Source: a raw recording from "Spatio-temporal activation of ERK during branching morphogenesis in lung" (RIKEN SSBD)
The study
The authors image ERK activity in embryonic mouse lungs expressing the cytoplasmic FRET biosensor hyBRET-ERK-NES, as an intact lobe or as mesenchyme-free epithelium in Matrigel with FGF1, FGF7 or the MEK inhibitor PD0325901, to study ERK in lung branching morphogenesis.

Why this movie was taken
It is the FGF1 condition of the isolated-epithelium cultures (E12.5 and Matrigel are inferred from the paper). FGF1, 500 ng/mL, was added about 4 h before recording. Two-photon. Rows: two fixed planes of one specimen, 24 µm apart (top plane 16, bottom plane 24 of 28); tissue can move through them. Left: YFP (FRET) emission, grey, nuclei unlabelled. Right: YFP/CFP ratio, blue (1.39, low ERK activity) through green to red (2.48, high), brightness following fluorescence. Saturated pixels are grey; colour in dim areas or debris is unreliable, and ratios cannot be compared between movies. The apical side faces the lumen. 127 frames, 10 min apart, 0 to 1260 min; 15 frames are black because files are unavailable. 0.757 µm/pixel. Background subtracted, ratio smoothed, downsized, not registered; no untreated control in this file.

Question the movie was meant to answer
How is ERK activity distributed in isolated lung epithelium cultured with FGF1, and how do it and tissue shape behave over time?

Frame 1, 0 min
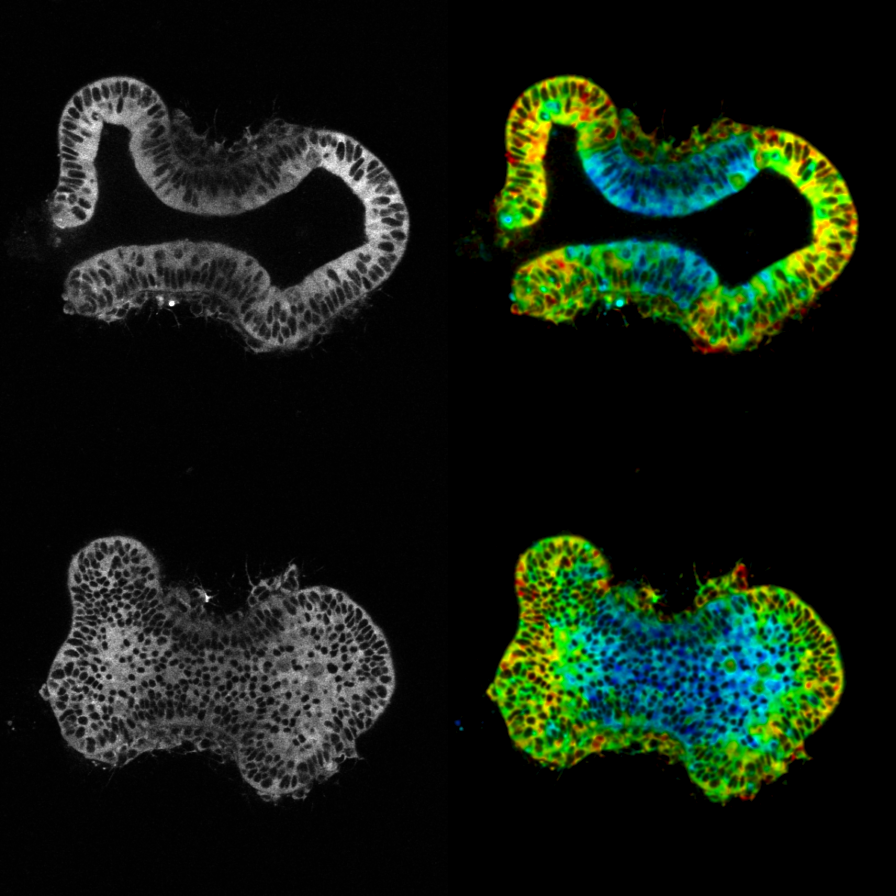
This is lung epithelium stripped of its mesenchyme: a single pseudostratified layer of tall cells, apical side facing a lumen and basal side facing Matrigel. The upper plane cuts the wall lengthwise, with elongated, unlabelled nuclei at staggered depths and an opening at one end. The deeper plane grazes the wall, so most of its central nuclei appear round.

In the intact lung, mesenchymal FGF10 stimulates distal tips through epithelial FGFR2b. Here FGF1 in the culture substitutes, acting through FGF receptors and Ras–Raf–MEK to activate ERK, which phosphorylates the sensor and raises FRET. With ligand added everywhere, the movie asks whether the epithelium still patterns ERK, and how that pattern accompanies shape change.

About 4 h after FGF1 addition, ERK activity is already regional. It is high in the outward-bulging ends and low in the waist, where the wall bends into the lumen; both planes agree. Curvature, prior tip–stalk identity or unequal ligand access could explain this, and one frame cannot separate them. Spindly cells on the waist's basal surface are probably residual mesenchyme, a possible local influence. A few rounded cells near the lumen are probably dividing; their higher ratio than neighbours in the waist may reflect mitotic kinases acting on the sensor rather than ERK.

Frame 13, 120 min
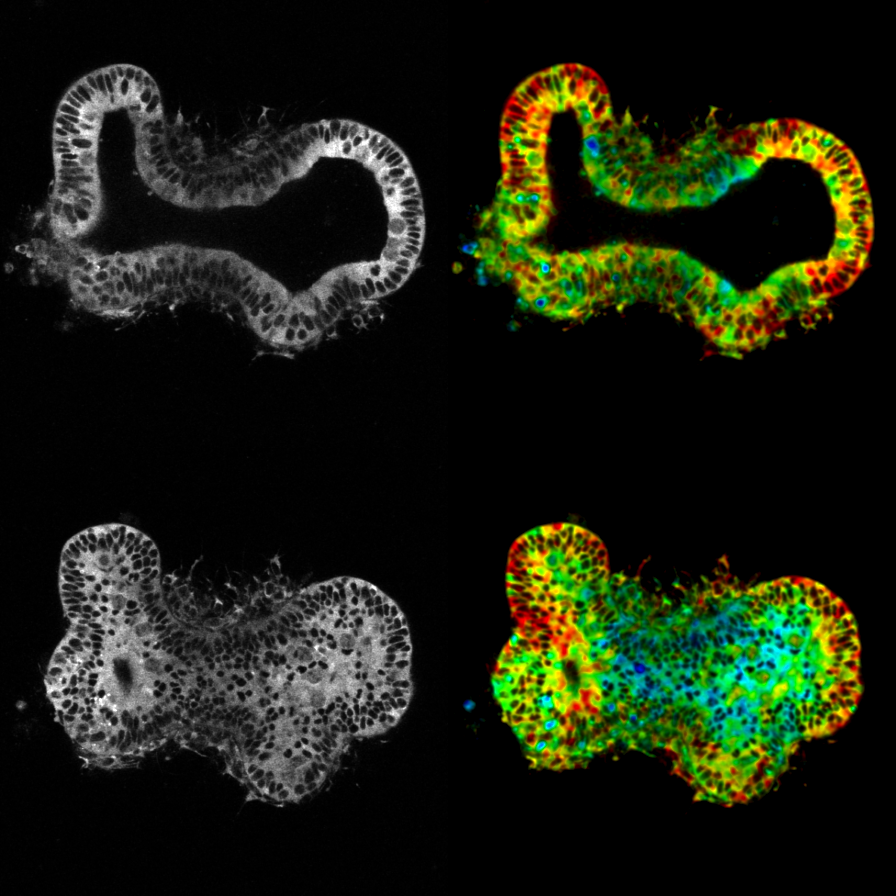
The epithelium raises ERK activity broadly while keeping its regional ranking. The sensor ratio climbs gradually in the waist, first along the wall bearing fewer residual mesenchymal cells (about 1.87 to 2.10) and then along the more heavily covered one (1.75 to 2.04); by 120 min most of the waist is intermediate, and the bulging ends are higher still. Continued FGF receptor signalling could cause this, with initially low-ERK cells responding late, but without an untreated control, drift cannot be excluded. The waist still bends into the lumen, so curvature alone does not fix a cell's ERK level, though it may bias it.

Meanwhile, the cut edges draw together and rounded cells fill the gap, nearly closing the opening in the upper plane. A luminal slit appears in the deeper plane by about 80 min and widens, and the lobes bulge outward slightly. The upper lumen had already widened at the waist, from about 22 to 31 µm by 70 min, while the end was still open, so trapped fluid is not needed to explain it; tissue drifting through the plane could also expose the slit. Small, low-ratio rounded cells near the cut edge are probably dying, with unreliable ratios.

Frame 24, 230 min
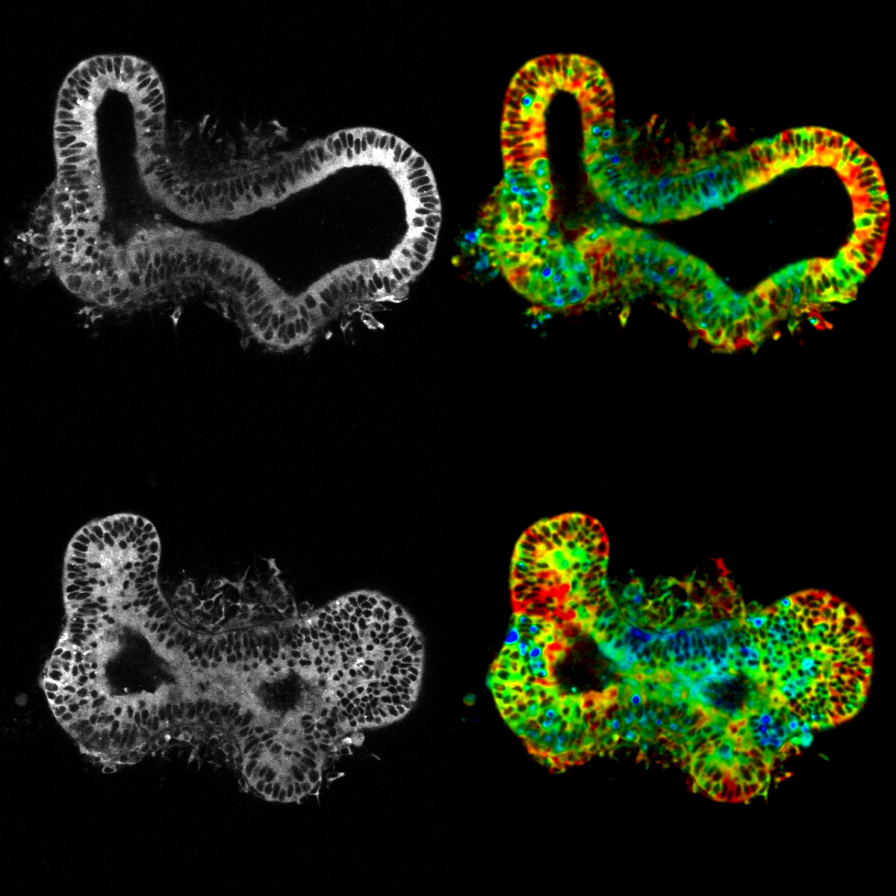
The epithelium is sharpening its contrast in ERK activity as its outline becomes more lobed. The outer cap of the large lobe stays high, while in the upper plane both waist walls drift back to a ratio of about 1.97, the less mesenchyme-covered wall falling more (from 2.10), and the flank between the large lobe and the small bulge starts to fall. In the deeper waist the ratio still creeps up, perhaps because the cut through it is changing, so the reversal is not general. In the deeper plane, the small bulge rounds into a bud with high ERK at its tip, and the crease beside it holds low-ratio cells. This supports a link with outward curvature without showing which comes first.

In the upper plane, the waist walls approach until they nearly touch, and cells that look multilayered here seal the cut end. The first luminal opening widens in the deeper plane and a second appears. Fluid accumulation may contribute, but the large lobe is now cut closer to its basal surface, so tilting or uneven growth may explain part of both changes. Scattered rounded, low-ratio cells persist near the seal and waist; some are probably dying.

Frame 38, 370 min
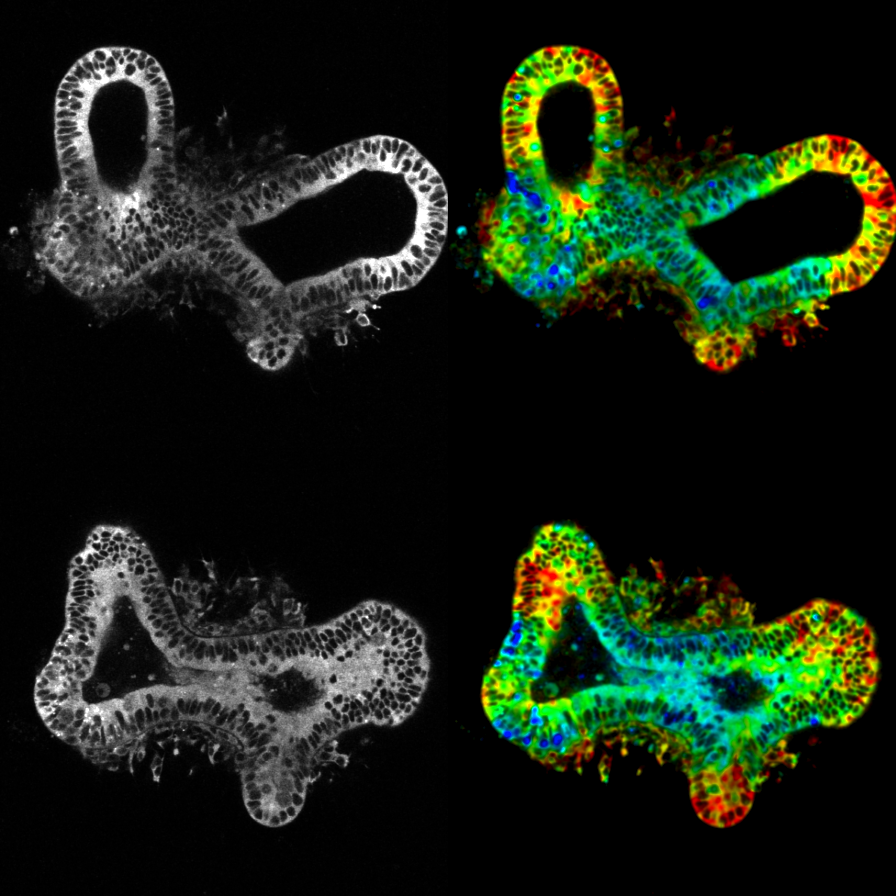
The epithelium is pushing out a new bud while ERK activity falls around the bud's base. The small bulge was already high at its tip before it lengthened. It has since advanced by nearly 20 µm, projects on a narrower neck and has a high sensor ratio across most of its end, while the adjoining flank of the large lobe and much of the waist have fallen. This order fits ERK promoting outgrowth, but it does not prove it, since the curvature was there too. Convexity alone is not enough: in the deeper plane the tall lobe's tip falls to intermediate (about 2.26 to 2.00), and the sealed end keeps clusters of low-ratio cells.

In the upper plane, packed cells separate the two cavities by 300 min, but the deeper lumen widens into a triangle with a slit toward its neighbour, so the lumen has probably shifted in depth rather than divided. The deeper sealed end is a continuous layer, so its multilayered look in the upper plane may partly be a grazing cut. Rounded bodies in the lumen are probably shed cells.

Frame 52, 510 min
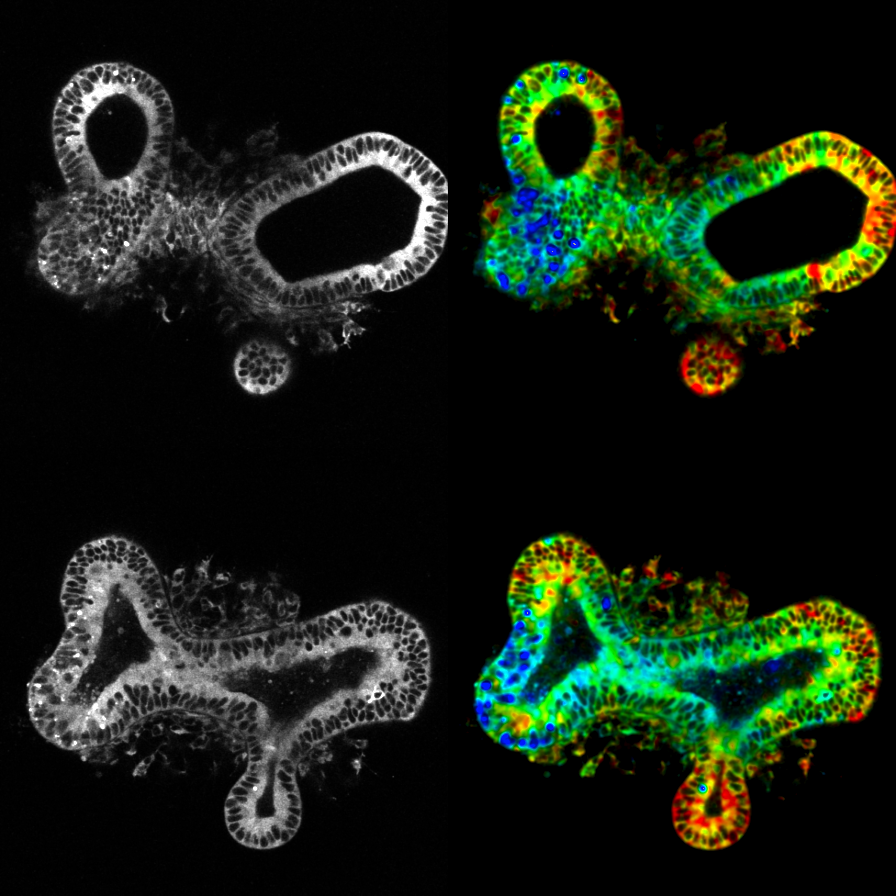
The epithelium is turning the small outgrowth into a hollow bud. A luminal slit appears in the deeper plane by about 440 min and opens by 510 min, reaching toward the main cavity through a narrow neck. The bud wall stays high in ERK activity, even along its sides, while the neck is intermediate and the adjoining waist remains low. ERK was therefore high before this lumen became visible. Lumen extension, perhaps with fluid entry, could open it, though growth through the plane may also expose it; the upper plane now cuts the bud as a separate, enlarging disc.

The upper plane is also losing the waist. By about 480–510 min the large lobe's wall rounds off into a closed end there, with loose, elongated cells in place of packed epithelium between it and the tall lobe, while the deeper waist stays continuous. The waist has probably narrowed or moved deeper.

The main deeper lumen extends into the large lobe, whose outer cap remains ERK-high. The tall lobe's deeper tip regained high ratios between about 380 and 490 min, so its earlier dip was weak evidence against a curvature link.

At the sealed end, rounded, low-ratio cells and bright fragments accumulate, suggesting damage or death rather than normal stalk-like ERK suppression.

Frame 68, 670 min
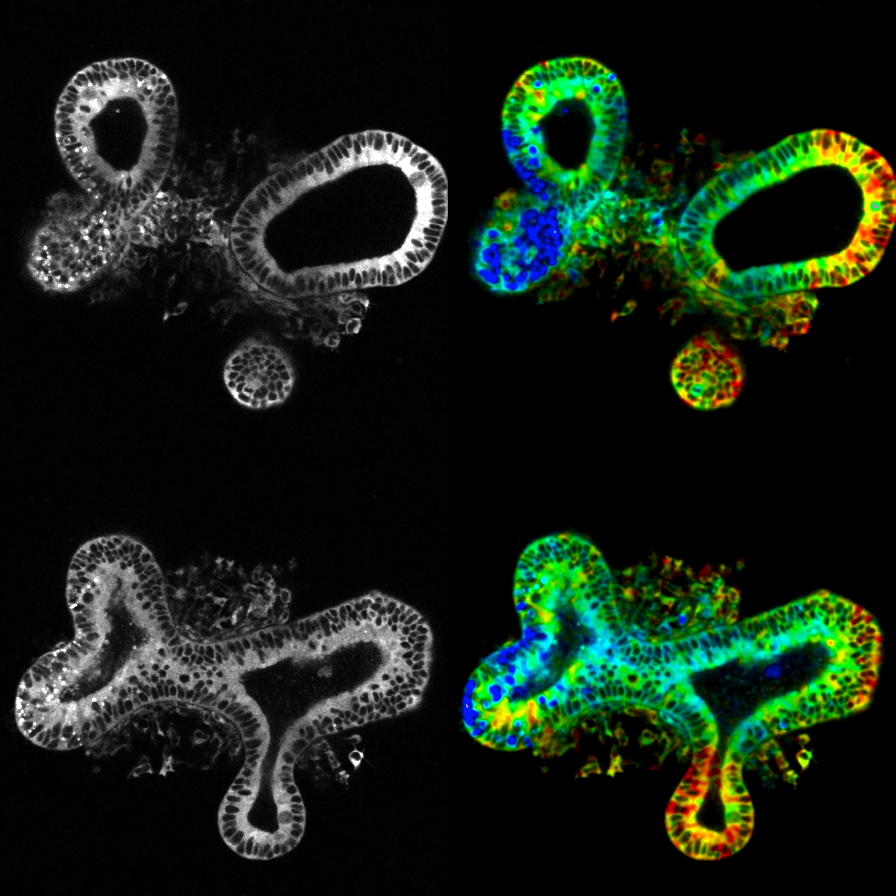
The epithelium has connected the new bud to the main cavity and is lengthening it into a short tube. In the deeper plane its narrow neck opens from about 560 min, and by 620 min one lumen runs through; outward advance then nearly stops. ERK activity no longer peaks at the bud's end: it rises in the neck to a ratio of about 2.4, strongest on the waist-facing side, while the outermost wall eases, and the upper plane's bud disc slips only from about 2.36 to 2.23, still high. The neck's basal surface curves inward, so outward curvature alone cannot set ERK. Perhaps ERK-high cells entered the neck from the bud, or local signalling or stretch activates it there.

The tall lobe also settles to intermediate ERK in both planes, whereas the large lobe's outer cap stays high. In the deeper plane a cleft deepens between the tall lobe and the sealed end, which rounds into its own lobe despite abundant low-ratio, punctate cells, probably damaged or dying. Some neighbours there keep higher ratios, so living epithelium probably drives this reshaping. Packed cells now separate the two deeper lumens, perhaps because the waist is grazed.

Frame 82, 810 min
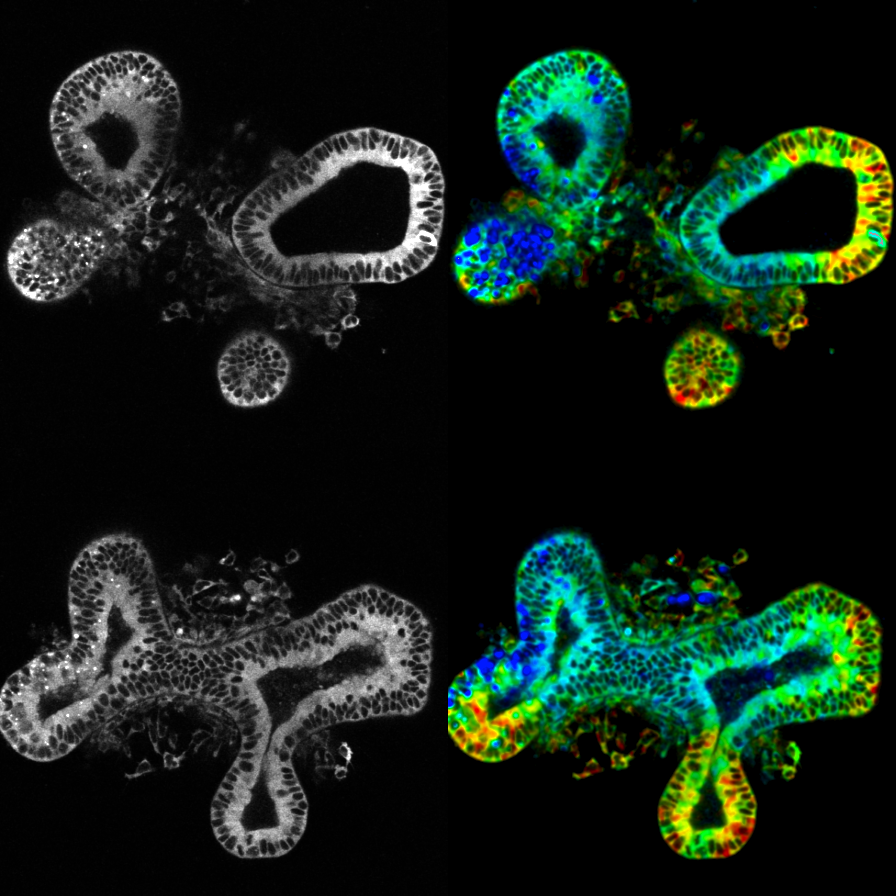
The epithelium is moving its high-ERK zone at the sealed end into a new distal tip while the neighbouring tall lobe shuts down. In the deeper plane, the outer, waist-side wall of the sealed end climbs to high ratios by about 740–760 min, and this lobe extends away from the tall lobe. Low-ratio, probably dying cells persist along the crease and in the upper plane, so surviving epithelium apparently drives the outgrowth.

The tall lobe falls to low-to-intermediate ERK in both planes without flattening: convexity is not sufficient to hold ERK high. Competition between neighbouring tips, damage or changed local signalling could explain this.

The small bud now widens, from about 67 to 75 µm in the deeper plane, without lengthening. Its luminal channel narrows to a slit, and the neck loses ERK unevenly: the wall facing the large lobe drops toward intermediate, while the waist-facing wall declines less, to about 2.1. In the upper plane the bud's disc keeps easing, to about 2.15, with high ratios gathering on its outer side. The waist and adjoining large-lobe flanks fall further, leaving the tip–stalk contrast clearer despite FGF1 supplied in the medium.

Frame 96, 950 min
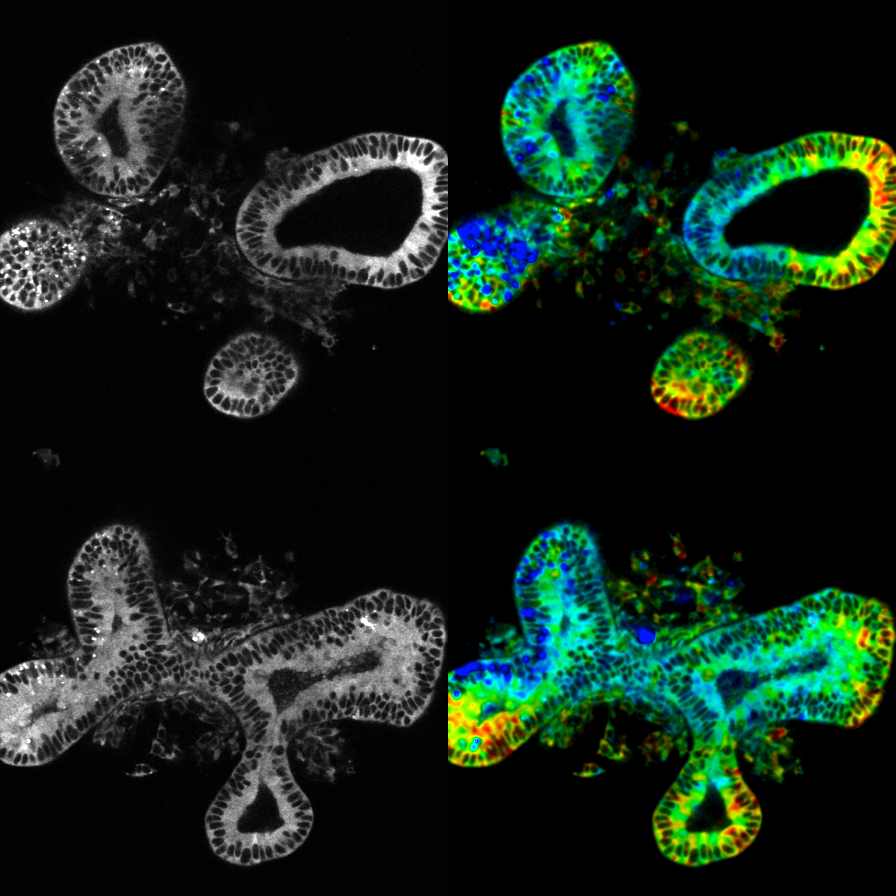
The epithelium is turning the small bud's neck into a stalk-like constriction while its end swells. The neck's waist-facing wall holds a ratio of about 2.1, flares briefly to about 2.3 near 860 min, then drops within 10 min to about 1.95 and stays low-to-intermediate to 950 min. So brief a flare looks like a pulse of signalling in a group of cells rather than a renewed plateau. The neck's channel also becomes hard to trace, while the bud's lumen broadens and the upper disc grows and begins to expose apical cytoplasm. The bud keeps enlarging even as ERK on its waist-facing wall eases in the deeper plane and its upper disc slips toward 2.1, so growth apparently does not need uniformly peak ERK.

The sealed end pushes out of the field with its waist-side wall still ERK-high; probably dying cells persist along the crease. The tall lobe stays mostly low in the deeper plane, but in the upper plane it forms a pointed tip with a small patch of higher ratios, perhaps a partial recovery.

The deeper lumens of the tall and large lobes narrow, as does the tall lobe's upper lumen, but the large lobe's upper lumen holds at about 4,900–5,000 µm², so a shifting cut is likelier than general deflation.

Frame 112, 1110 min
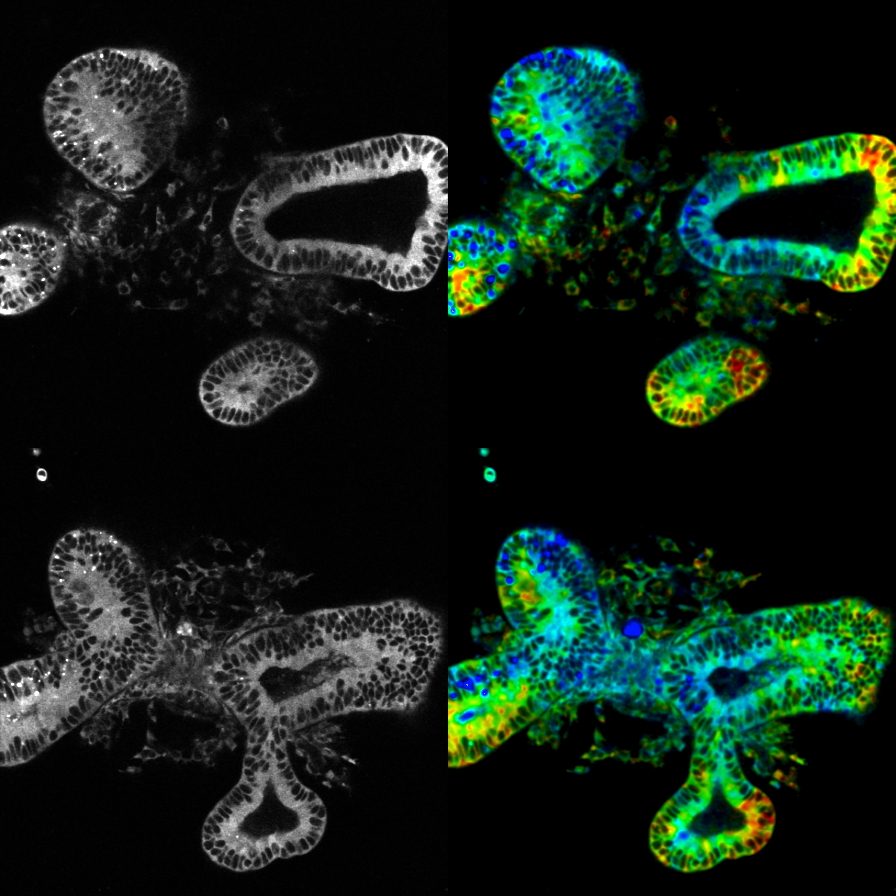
The small bud's end is broadening, and its ERK activity is becoming uneven. In the deeper plane, high ratios gather on the wall facing the large lobe from about 980 min, while the opposite lower wall eases. Its lumen spreads into a triangle, with one corner reaching into the neck. In the upper plane the disc stretches into an oval, and from about 980 min its two ends carry higher ratios than its middle, a difference that persists to 1110 min. Over the same period the deeper plane's outer wall flattens and from about 1000 min carries a shallow dent of 2–3 µm, while the upper outline stays smooth until about 1100 min. This is probably the start of tip splitting, with shape and ERK pattern changing together.

In the deeper waist, packed epithelium gives way to dim, fibrous material from about 1030 min, and the large lobe's epithelium rounds off beside it. The waist has probably narrowed or moved out of plane; loss of continuity is not established. The large lobe's deeper cap falls but is now grazed, and its upper cap remains ERK-high.

The tall lobe's recovery at its upper tip did not last; a modest rise appears along its outer flank instead. The sealed end shows fewer low-ratio cells, through clearance or movement out of the plane.

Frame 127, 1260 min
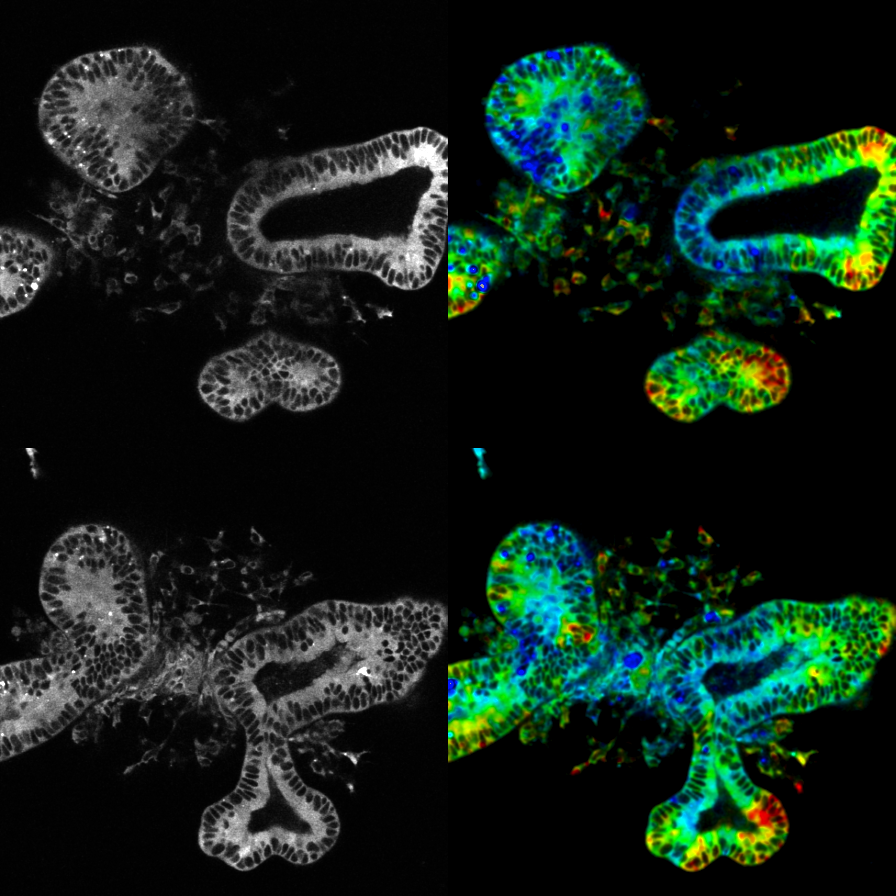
The small bud is splitting its tip in two. The outer wall's dent deepens into a cleft in both planes: it reaches about 5 µm by 1160 min, the upper plane steepens to about 8 µm by 1180 min, and both are near 10 µm by 1260 min. The deeper lumen spreads toward both daughter tips and back up the neck. In the upper plane, the middle cells stay low-to-intermediate (about 1.9) throughout, and the daughters are unequal, the one nearer the large lobe holding about 2.2 and the other about 2.0. ERK patterning could help position the split, but the first shallow dent and the two ERK-higher ends arose over the same period, so neither clearly leads. In the deeper plane, some cells beside the notch stay high.

In intact lungs, smooth muscle has been linked to tip bifurcation. Here no mesenchymal cells are visible at the cleft, so probably unequal epithelial growth shapes it, perhaps helped by apical constriction, which a model of mouse lung proposes can promote tip splitting (PMC11364422).

The large lobe's upper cap also has high ERK at two corners, with its lower corner bulging. The tall lobe broadens in the upper plane while mostly low, but its lumen has left that plane, so a shifting cut may explain the broadening. Waist continuity remains unresolved.

